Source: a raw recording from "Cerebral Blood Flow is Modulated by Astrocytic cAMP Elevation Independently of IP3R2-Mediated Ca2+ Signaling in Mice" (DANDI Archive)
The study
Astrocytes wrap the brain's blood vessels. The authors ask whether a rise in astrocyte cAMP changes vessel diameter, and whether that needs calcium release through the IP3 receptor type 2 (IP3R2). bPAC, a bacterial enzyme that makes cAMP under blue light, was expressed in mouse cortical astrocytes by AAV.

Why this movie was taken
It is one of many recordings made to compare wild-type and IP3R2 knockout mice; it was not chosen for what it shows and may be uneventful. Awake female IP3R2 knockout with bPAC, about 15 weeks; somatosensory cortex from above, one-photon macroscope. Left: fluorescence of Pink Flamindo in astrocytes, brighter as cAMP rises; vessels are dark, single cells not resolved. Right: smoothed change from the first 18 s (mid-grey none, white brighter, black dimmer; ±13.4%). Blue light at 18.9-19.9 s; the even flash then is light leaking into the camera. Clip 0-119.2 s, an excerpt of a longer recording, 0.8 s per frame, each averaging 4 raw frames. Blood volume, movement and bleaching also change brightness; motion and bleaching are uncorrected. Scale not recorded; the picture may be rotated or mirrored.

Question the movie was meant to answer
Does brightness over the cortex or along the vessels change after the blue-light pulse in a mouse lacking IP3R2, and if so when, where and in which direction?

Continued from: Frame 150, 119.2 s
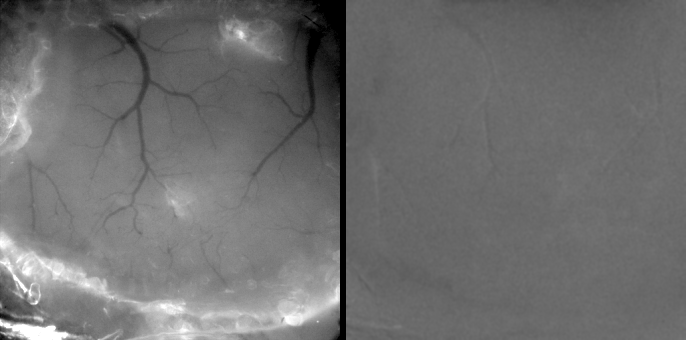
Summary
Astrocytes press endfeet against cortical vessels, and bPAC lets blue light raise their cAMP without receptors. Before the pulse, Pink Flamindo showed no sustained rise, while both vessel trees swung slightly darker and brighter than baseline. The pulse (19.2 s, partly 20.0 s) added leaked light. By 20.8 s a broad gain remained, about 12% at the lower centre. It sagged by 23.2 s and was highest at 25.6 s, but tissue beyond the responding cortex swung too, as in shared swings before the pulse. Astrocyte cAMP therefore probably reached most of its height within about 1 s of the light ending and stayed near it to about 32 s.

The gain then declined unevenly. The lower centre's excess over tissue beyond the lower margin halved by about 65-70 s, and its last trace lay between the trees. Phosphodiesterase clearance probably drove this; a shared loss of 2-3% left the map below baseline by the end. The left tree was on average darker from about 29 to 58 s, with faster swings superimposed and a return to its pre-pulse level at 36.0 s, together with a small tissue shift.

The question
This movie answers the question partly. Cortical brightness clearly rises after the pulse without IP3R2: it is broad at 20.8 s, near its height to about 32 s, much reduced by 74.4 s and nearly gone by 114.4 s. A cAMP rise is the likeliest cause. Blue light alone raised Pink Flamindo little in cultured cells [PMC5544736], but sensor effects and blood volume are not excluded here.

Along the vessels, the main change is darkening. The light lost over the left tree averages about 3-10% more than before the pulse from 28 to 56 s, peaking near 33 s, and returns to baseline by about 64 s; the right tree follows more weakly. Widths rise by only a few percent, at the limit of resolution. More blood, slight dilation or less oxygenated blood could do this. Similar darkening appears in a repeat of this mouse, another knockout and a wild type, so it does not seem to require IP3R2. Without a light-only control, it cannot be assigned to cAMP. One knockout recording cannot settle whether IP3R2 matters.

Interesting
1. Cortex around the left tree recovers by 66.4-84.0 s, while gain lasts longer between the trees and at the lower centre. Lower light dose, less bPAC or faster phosphodiesterase clearance could explain this. I am confident of the pattern but not the cause. Mapping the beam and bPAC expression, then blocking phosphodiesterases, would separate these.

2. The bright lower-centre spot first gains about 90% as much as its surroundings, but only about 60% at 55.2 s and almost nothing at 74.4 s. Fixed background fluorescence would keep this share constant, so its cAMP probably falls earlier, perhaps because reactive astrocytes hold less bPAC or more phosphodiesterase. I am moderately sure of the early recovery. Histology for bPAC, sensor and reactive astrocytes would test it.

3. Two thin diagonal lines in the lower cortex, matching no dark vein, darken from 20.8 s and stand out at 34.4 and 55.2 s as the trees fade. They may be arterioles filling, with better oxygenated blood then lightening the veins; I am unsure. Imaging at two haemoglobin-sensitive wavelengths, with and without bPAC, would tell.

